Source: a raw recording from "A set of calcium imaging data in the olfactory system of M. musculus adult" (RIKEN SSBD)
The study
Two-photon GCaMP imaging of the living adult mouse olfactory system (sensory neuron cell bodies, their axon terminals in glomeruli, and mitral/tufted cells), comparing activity during nasal airflow and during odors at several dilutions.

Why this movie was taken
It is one trial of an odor series, here butyric acid at 1:100 (dilution inferred from the file name), in a tracheotomized mouse with artificial sniffing, one cycle per 0.6 s (inferred). GCaMP3 brightens when calcium rises; the labelled structures are inferred to be mitral/tufted cell dendrites in glomeruli. Both panels show the same 509 x 509 µm field (1.99 µm per pixel). Left: fluorescence in gray, fixed contrast, lightly smoothed. Right: dF/F against the mean of 48-53 s, blurred by 4 µm: black no change, red +30%, yellow +80%, white +150% or more, blue -25%, cyan -50%. 88 frames, 0.429 s apart, 3-frame running mean, cover 39.9-77.3 s of an 81 s recording. Stimulus times were not recorded; odor onset is only inferred, at about 55 s. There is no motion or bleaching correction and detector offset was not subtracted. Single sniffs cannot be resolved; fast flicker or banding may be aliasing.

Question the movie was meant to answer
Does calcium signal in the field change around the odor presentation, and if so where, when, in which direction and for how long?

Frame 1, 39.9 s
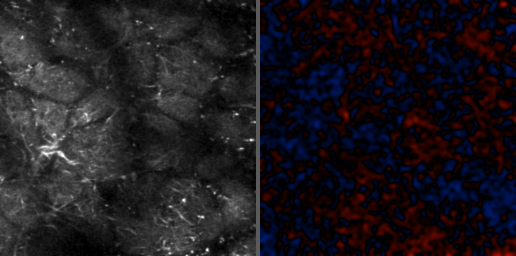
The field is a patch of olfactory bulb glomerular layer, apparently at rest before the odor. Rounded patches of fine neuropil, many about 70-120 µm across, fit glomeruli; the GCaMP3 in them is probably in mitral/tufted cell dendrites, and the bright branching processes in one cluster look like thick dendrites entering their tufts. The darker seams probably hold unlabelled juxtaglomerular cells and vessels.

In mouse, each glomerulus collects axons from sensory neurons expressing one odorant receptor, which release glutamate onto the tufts of its own mitral/tufted cells. Local interneurons inhibit both sides, so an odor can raise calcium in some glomeruli and lower it in others. Sensory neurons also respond to airflow, with strength that differs between glomeruli [PMC13116878], so artificial sniffing alone may drive these cells. Butyric acid, a short-chain fatty acid, will test which glomeruli depart from that state, in which direction and for how long.

At present no glomerulus stands out as strongly active: dF/F is a weak mosaic of rises and falls of about 5% or less, mostly without glomerular outlines. The opening frame is noisier than a normal three-frame mean, probably because it averages fewer exposures, so its broader patches could be noise or poorly averaged sniff-driven activity as well as ongoing firing. Resting brightness reflects indicator level as well as calcium, so it does not rank activity.

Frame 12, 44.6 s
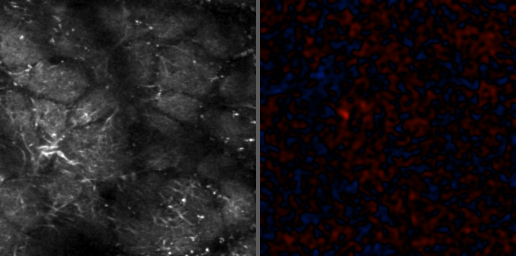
The glomeruli are still at baseline: no tuft neuropil shows a sustained calcium rise or fall. The broad patches seen at 39.9 s, including the drop over a large glomerulus beside the bright-dendrite cluster, have largely dissolved within a second. That argues against slow drift as their cause and fits brief fluctuation or noise better.

Around 42.5-42.9 s most of the field leans upward, but only by about 2% on average, then returns toward mixed by 44.6 s. Because this lean ignores glomerular borders, it does not look like receptor-specific input. Weak shared drive from airflow or network state could produce it, but so could a small focus or brightness shift.

A tiny spot now lies on bright dendrites in a small glomerulus, about 20% above reference where the rest of the field varies by about 6%. A weaker one was there at 39.9 s but not clearly in between. The image stays registered to within a fifth of a micrometre and no matching fall lies beside the spot, so a local calcium transient is likelier than sideways movement; a small change in depth is not excluded. Any odor response will have to exceed this background and fill a glomerulus.

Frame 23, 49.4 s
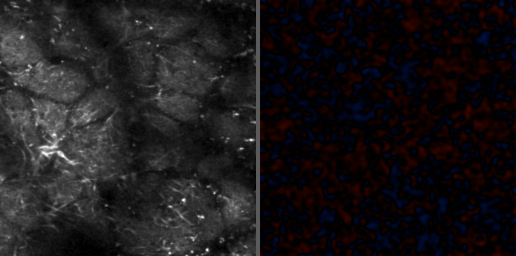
The glomeruli remain at rest, but one small glomerulus beside the thick-dendrite cluster shows a brief local fluctuation. The spot on its bright dendrites persists from 44.6 to 45.5 s at about +20%, while a weak halo of about 6% spreads into the neighbouring neuropil, and both are gone by 46.8 s. That glomerulus then leans slightly below reference through about 47.6 s.

The halo makes a calcium transient more plausible. External tufted cells are known from other work to burst intrinsically [PMC13116878], and a burst in one cell's tuft could look like this. A slight change in depth of the bright processes is not excluded, especially as the same spot has recurred.

A faint rise over the large neighbouring glomerulus around 46.3-46.8 s spills past its border and fades, so it is not a clear glomerular event. By 49.4 s the tufts look quieter, but this moment lies inside the 48-53 s reference, which flattens dF/F and cannot be taken as falling activity.

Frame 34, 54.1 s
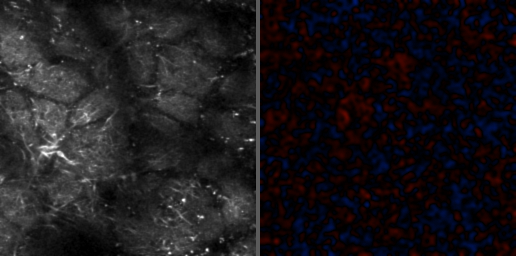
The glomeruli are still close to baseline, but two of them now lean weakly upward just before the inferred odor onset. Until 53.2 s the tufts only fluctuate: much of the field drifts up near 50.2 s, then down through 51-52.4 s, by about 1% either way and across glomerular borders, as a shared airflow or network influence, or a small focus shift, would.

At 54.1 s the weak rises are more local. One occupies part of the streaky glomerulus beside the thick-dendrite cluster; the other covers a paler glomerulus across the dark seam, which had dipped about 5% below reference at 52.4-52.8 s. Each averages only +4-5% over its glomerulus, and the first made a similar rise at 50.2 s and lost it by 51.1 s. Ongoing bursting in its tufted cells is therefore as likely as early odor input. Because onset time is only inferred, an early response remains possible; it would have to persist and grow within these glomeruli.

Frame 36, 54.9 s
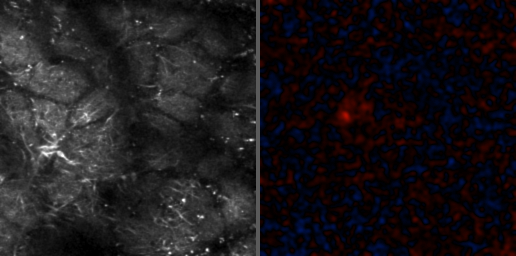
One glomerulus, the streaky one beside the thick-dendrite cluster, now shows a small calcium rise that fits its own borders. At 54.5 s the weak partial rise of 54.1 s has spread through most of its tuft neuropil, averaging about +8%, while neighbouring glomeruli stay mixed. By 54.9 s the broader rise is patchier and slightly weaker, and the spot on its bright dendrites holds near +20%. Slight movement would more likely give paired rises and falls along bright processes; none appears, and a shared rise through the finer neuropil favours real calcium entry.

Mitral/tufted cells of this glomerulus are probably being depolarized together, by glutamate from their sensory axons or by a spontaneous burst that spreads through the tuft. The same spot reached the same strength in the 44.6-45.5 s fluctuation, with a halo nearly as large, so this looks more like a repeat of that event than an odor response. The paler glomerulus across the seam has lost its rise by 54.9 s, so it was background fluctuation.

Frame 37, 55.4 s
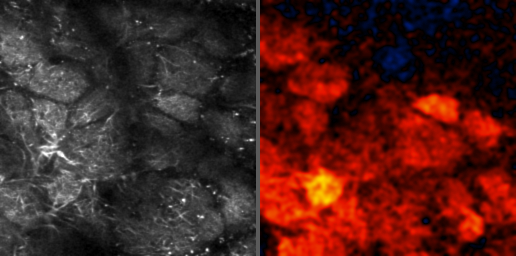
Many glomeruli now switch on together, almost certainly because butyric acid has reached the sensory neurons. The small glomerulus just below the thick-dendrite cluster goes from baseline to about +65% in one frame step, and the rise fills its tuft. The compact glomerulus across the dark seam reaches about +40%, its neighbours roughly +20-40%, with weaker rises in many others. Probably their sensory axons release glutamate, and calcium enters the mitral/tufted tufts. Frame averaging blurs the exact onset and probably understates the newest rise.

The glomerular borders argue against a global brightness shift. The tufts near the top have not risen, probably because the scan passed them before the odor took effect: in two other trials of the same field the same part also lags. The diffuse increase between tufts may be out-of-focus fluorescence or weaker input. One upper glomerulus reads about 6% below reference, no lower than it wandered at 52.4-52.8 s, so this is not good evidence of inhibition.

The streaky glomerulus returns to within a few percent of baseline, and neither other trial shows a rise in it just before the odor. Its 54.5-54.9 s event was therefore probably spontaneous bursting, not early odor drive.

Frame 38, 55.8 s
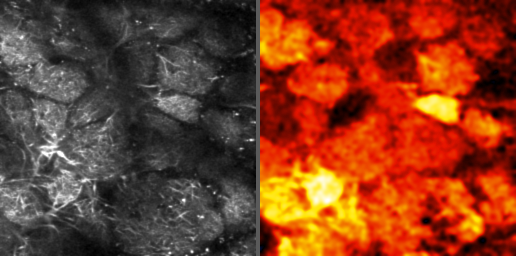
The mitral/tufted tufts are now filling with calcium across nearly the whole field. The small glomerulus below the thick-dendrite cluster climbs from about +65% to +120%, and the compact one across the dark seam more than doubles, to about +100%. Thin processes entering that compact glomerulus also brighten; these are probably dendrites carrying calcium driven by spikes.

The large glomerulus just above it was almost silent at 55.4 s and now reaches about +50%, strongest along its dendrites, while the top of the field also joins. These tufts repeat, one frame later, the steps their neighbours made before, which is what a raster scan and frame averaging make of one abrupt arrival; the delay is therefore probably not slower input.

The streaky glomerulus stays near +5% amid active neighbours, so recruitment remains selective; scattered light could even hide inhibition there. The upper glomerulus that had read low is now about 12% above reference, as its neighbours would predict.

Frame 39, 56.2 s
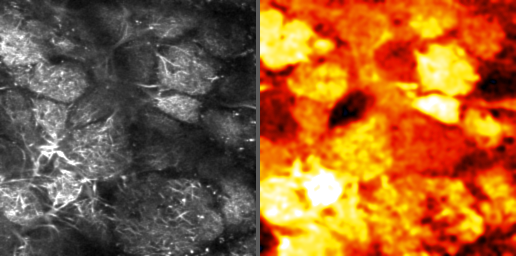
The odor response is still building: the mitral/tufted tufts of most glomeruli take in more calcium, and the contrast between glomeruli sharpens. The glomerulus below the thick-dendrite cluster now exceeds +150%, the top of the scale. The compact one across the seam approaches that level, and its entering processes brighten too. The large glomerulus above it roughly doubles, to about +100%, following its neighbour by about one frame at a similar rate, as the scan order predicts. Their near-equal steps are what frame averaging makes of an abrupt rise, so the true calcium entry may be faster.

Some glomeruli barely join: the pale one below the compact glomerulus holds near +35%, and a dim one at the lateral edge stays near baseline. The streaky glomerulus reads only about +5% although its neighbours stand at +70% or more and should scatter light into it. Its own signal may therefore be held down, by inhibition, weak sensory input or loss of spontaneous drive. In another trial of this field it dips about 5% below reference at this stage, which makes an early suppression more plausible.

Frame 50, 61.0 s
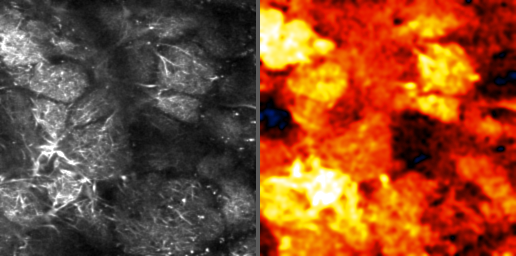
The odor response now splits into sustained excitation, partial adaptation and withdrawal. The glomerulus below the thick-dendrite cluster stays white because it exceeds the scale, but its fluorescence is already falling, to about +145% by 60.5 s; the bright upper one beyond the streaky glomerulus eases from about +125-135% to +110%. The compact one drops to roughly +80% by 57.1 s and then levels off at about +70-85%. Receptor adaptation, presynaptic inhibition of sensory axons or feedback onto the tufts could cause the early decay.

The pale glomerulus below the compact one falls from about +35% back to reference by 57.5 s, parts of it about 5% lower, then starts to recover. One at the field's edge near the cluster settles about 5% below reference. In two other trials of this field that edge glomerulus starts brighter and falls by about 24% and 36%, to nearly the same final brightness, so the odor seems to remove its resting drive, which here was already small. Inhibition by local interneurons is possible, but in other work suppressed mitral/tufted calcium nearly always came with reduced glutamate input [PMC8059884], so weaker sensory release may suffice.

The streaky glomerulus instead rises to about +25% by 58 s, so any inhibition there was brief or is now masked. Diffuse signal peaks near 56.7 s and subsides.

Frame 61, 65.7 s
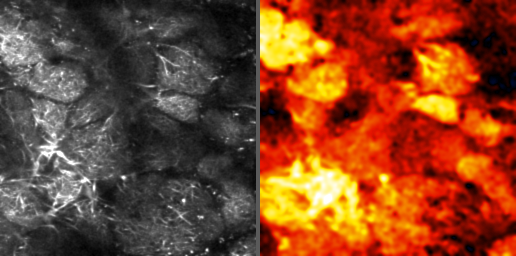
The odor response is being redistributed about ten seconds after onset: withdrawn tufts recover while excited ones diverge. The pale glomerulus climbs from near reference to roughly +20%, mostly after 61.8 s, and the suppressed glomerulus at the field's edge returns to reference. Since diffuse signal is falling meanwhile, scattered light is unlikely to explain this; inhibition is probably waning, or sensory excitation is building slowly. Slowly facilitating glutamate input is known in other bulbs [PMC8059884].

The compact glomerulus edges up from about +80% to +90%, so its early drop was not simple progressive adaptation. Its larger neighbour keeps fading, to about +60%, while its thick dendrites stay brighter. One small glomerulus near the far edge rises slowly to about +60%, another holds near +55%, and the streaky one between the cluster and the dark seam sinks from about +25% to +9%. The glomerulus below the cluster also declines, to about +130%.

Opposite trends argue against bleaching. The tufts also ripple by 3-4% every 1.5 s, the alias expected from 0.6 s sniffs sampled every 0.43 s, and frame averaging shrinks this about fivefold. The compact and streaky glomeruli ripple about half a cycle apart, as in two other trials, so sniff-timed drive probably continues, at different phases in different glomeruli.

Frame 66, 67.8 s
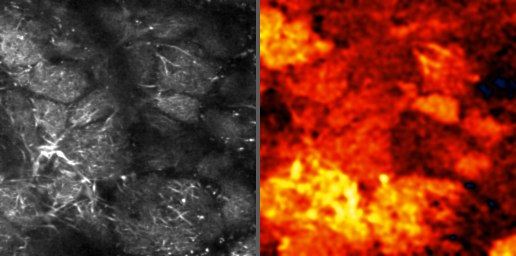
The odor drive now seems to be ending: mitral/tufted tufts that had been excited for about twelve seconds lose calcium together. The glomerulus below the thick-dendrite cluster, already easing, dims faster after 67.0 s. From 67.4 to 67.8 s the compact glomerulus falls from about +80% to +50%, the bright upper one from about +85% to +55%, and the two near the far edge by about 20 points each. The same collective fall occurs at nearly the same time in two other trials, which fits butyric acid leaving the sensory neurons far better than separate adaptation; GCaMP3 decay and frame averaging blur the true stop.

The streaky glomerulus between cluster and seam moves the other way, from about +9% to +32% in that same step. This looks like an offset response: release from inhibition, rebound firing, or return of an airflow drive the odor had displaced. The large glomerulus across the seam from the cluster only edges from about +52% to +60%, little more than its sniff-timed ripple. Opposite changes with dendrites still sharp argue against defocus. The pale glomerulus slips back to about +15%, so its late rise probably depended on odor.

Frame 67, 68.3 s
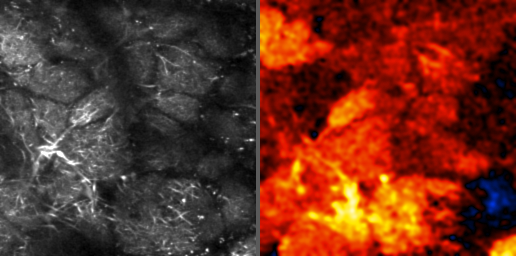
The mitral/tufted cells are moving into an off-response, as odor-excited tufts empty of calcium while a different set switches on. The streaky glomerulus between the cluster and the seam climbs from about +30% to +50-55%, filling its outline, and the thick dendrite linking it to the cluster brightens with it. That link suggests its own principal cells are firing, rather than scattered light. Release from inhibition or rebound could drive this, though late sensory input is not excluded.

Its large upper neighbour falls from about +35% to near reference. The compact glomerulus drops to roughly +25%, and the one below the cluster to about +33%, while the dendrites beside it stay above +100%. The large glomerulus across the seam holds near +60%.

At the far edge, a glomerulus beside that large one, excited by the odor, drops to about 10% below reference. GCaMP3 decay alone cannot take it below baseline, and it undershoots by 15-20% after the odor in two other trials too, so reduced sensory or airflow drive, or interneuron inhibition, is likely.

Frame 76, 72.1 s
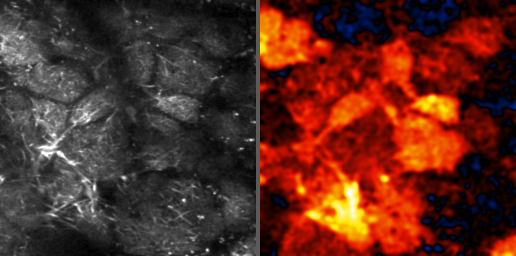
The bulb is now in a staggered off-response in which glomeruli fire at different delays rather than simply relaxing to baseline. The strongest signal lies in thick dendrites beside the glomerulus below the cluster, joined to the cluster by a thick process: they peak near +140% at about 69 s while that glomerulus itself has fallen to about +30%. The pale glomerulus, which had only reached about +20% late in the odor, jumps to about +50% by 69.1 s, peaks near +60% at 70.4 s and fades. Overshooting its pre-odor level suggests rebound firing or unusually low inhibition while airflow continues, not mere recovery.

The compact glomerulus above it, odor-excited earlier, follows about 0.7 s later, reaching about +75% by 70.0-70.4 s and holding to 71.7 s. Its lag and the separate border argue against scattered light, and its fall at 67.8-68.3 s was a pause, not the end of its activity.

The glomerulus at the field's edge near the cluster, suppressed by odor, flares to about +40% at 69.1 s, then sinks to reference by 71.7 s. The streaky one peaks at about +60% near 68.7-69.6 s and declines.

At the far edge, the off-suppressed glomerulus returns to reference after 70 s, so its suppression lasts only a few seconds. Late input from residual odor could still contribute to the rises.

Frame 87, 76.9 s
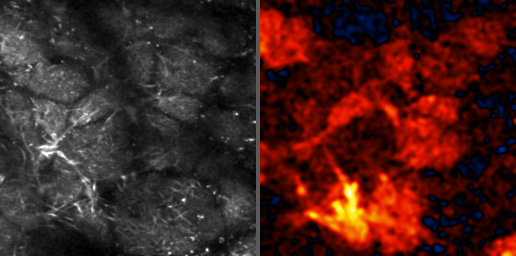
The off-response is now winding down: tufts lose calcium over several seconds, and no new glomerulus switches on. The compact glomerulus falls fastest, steadily from about +70% to just under +30%. The pale glomerulus, the streaky one between cluster and seam, and the bright upper one decline more gradually, each from about +45% to +25%. Their time constants of roughly 6-12 s far exceed the second or so in which several tufts fell at odor offset, so indicator decay does not set the pace: firing is probably tapering as rebound excitation fades and inhibition is re-established; residual odor could also be clearing.

The glomerulus below the cluster has nearly finished, dropping from about +35% to +10%. The dendrites beside it remain near +100%, perhaps because their cells still fire or because thick dendrites clear calcium slowly. The large glomerulus across the seam declines only slightly on its cluster-facing side, to about +30%.

The bulb has therefore not reset: about 21 seconds after the first responses, several glomeruli remain above their pre-odor level. Weak negative patches at the top are only a few percent here, but deeper ones lie in the same places after the odor in two other trials, so a small real loss of resting activity is plausible.

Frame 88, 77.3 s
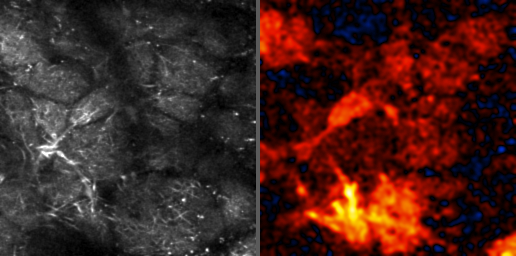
The off-response still carries glomerulus-specific rises and falls while it fades. The compact and pale glomeruli drop together within one frame step, from about +25% to +15%, while the streaky one between cluster and seam rises from about +27% to +35% and the large one across the seam from about +31% to +42% on its cluster-facing side. The dendrites beside the glomerulus below the cluster stay near +100%.

This step is probably a sniff seen at one phase, not a new trend. The frame is less smoothed than the others, so sniff-timed signal shows more, and these two pairs of glomeruli already rippled about half a cycle apart. In two other trials the same final step runs the opposite way: the compact glomerulus rises while the streaky and large ones fall. Airflow therefore probably still paces the tufts, with different glomeruli active at different phases of the sniff.

Overall, butyric acid most likely evoked broad but selective excitation from about 55 s, focal suppression, and a staggered off-response after about 67 s. Several glomeruli still exceed baseline, so full recovery was not captured.

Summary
In each glomerulus, sensory axons carrying one odorant receptor type excite mitral/tufted tufts, and local interneurons adjust that input and output. GCaMP3 reports the resulting tuft calcium.

Until about 54 s the tufts fluctuated weakly. At 54.5-54.9 s one streaky glomerulus beside the thick dendrites rose alone by about 8%, probably in a spontaneous burst like that at 44.6-45.5 s. From 55.4 s most glomeruli brightened within their own borders, some reaching +100-150% or more by 56.2 s, while the streaky one stayed near +5%. Over the next ten seconds some tufts eased and then held, some declined, the pale one returned to reference, and one at the field's edge fell slightly below it. From 67.4 s many excited tufts dropped together as the streaky one rose, and activity continued in staggered steps to 77.3 s. A weak sniff-timed ripple ran through odor and off-response.

The strongest late signal lies in thick dendrites beside the glomerulus that was brightest at 56.2 s, not in that glomerulus.

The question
Yes, calcium changes strongly around the inferred odor time. Broad, uneven increases begin at about 55.4 s (clear at 56.2 s) and last about 12 s in many glomeruli. Decreases below reference are small and focal: about 5% at the field's edge from 57 s, and 10-15% in a far-edge glomerulus at 68.3-70 s. Other glomeruli rise after 67.4 s, and several remain elevated at 77.3 s, so the full duration is unknown.

Two other butyric acid trials of the same field repeat the onset, the collective fall near 67 s and most of the off-response within about a frame. The link to a timed stimulus is therefore strong, although stimulus times and a blank trial are missing, so odor and airflow effects cannot be separated fully. Glomerular borders, opposite changes and stable registration argue against bleaching or movement as the main cause; without offset subtraction, percentages cannot rank glomeruli.

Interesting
1. Some responses change across trials, assuming file numbers give their order. The streaky glomerulus peaks above +150%, then near +45%, then near +27% here. The edge glomerulus falls by about 36%, 24% and 5% as its resting brightness declines, ending equally dim each time, and a small far-edge one is suppressed in the first trial yet slowly excited here. Suppression may mostly be loss of ongoing or airflow-driven activity, and other work finds suppressed mitral/tufted calcium nearly always paired with reduced glutamate input [PMC8059884]. Confidence is high for the pattern, low for the mechanism. Test with air-only and no-airflow trials and glutamate imaging in the same tufts.

2. The off-response is orderly. In all three trials a far-edge glomerulus excited by odor undershoots by 13-19%, the pale glomerulus overshoots to about +60%, and dendrites below the cluster stay near +70-100% at the end. Rebound, lost inhibition, residual odor or slow dendritic calcium clearance could explain these. Confidence is high for the pattern, low for cause. Test with measured odor washout, longer recordings and electrophysiology from the same cells.

3. The tufts ripple at the alias of the 0.6 s sniff, and the compact and streaky glomeruli, scanned at the same moment, ripple about half a cycle apart in every trial. Different glomeruli may thus be driven at different sniff phases; mitral and tufted cells are known to lock to sniffing with different timing [PMC7378796]. Confidence is high for the ripple, moderate for phase. Test with faster imaging and recorded airflow.

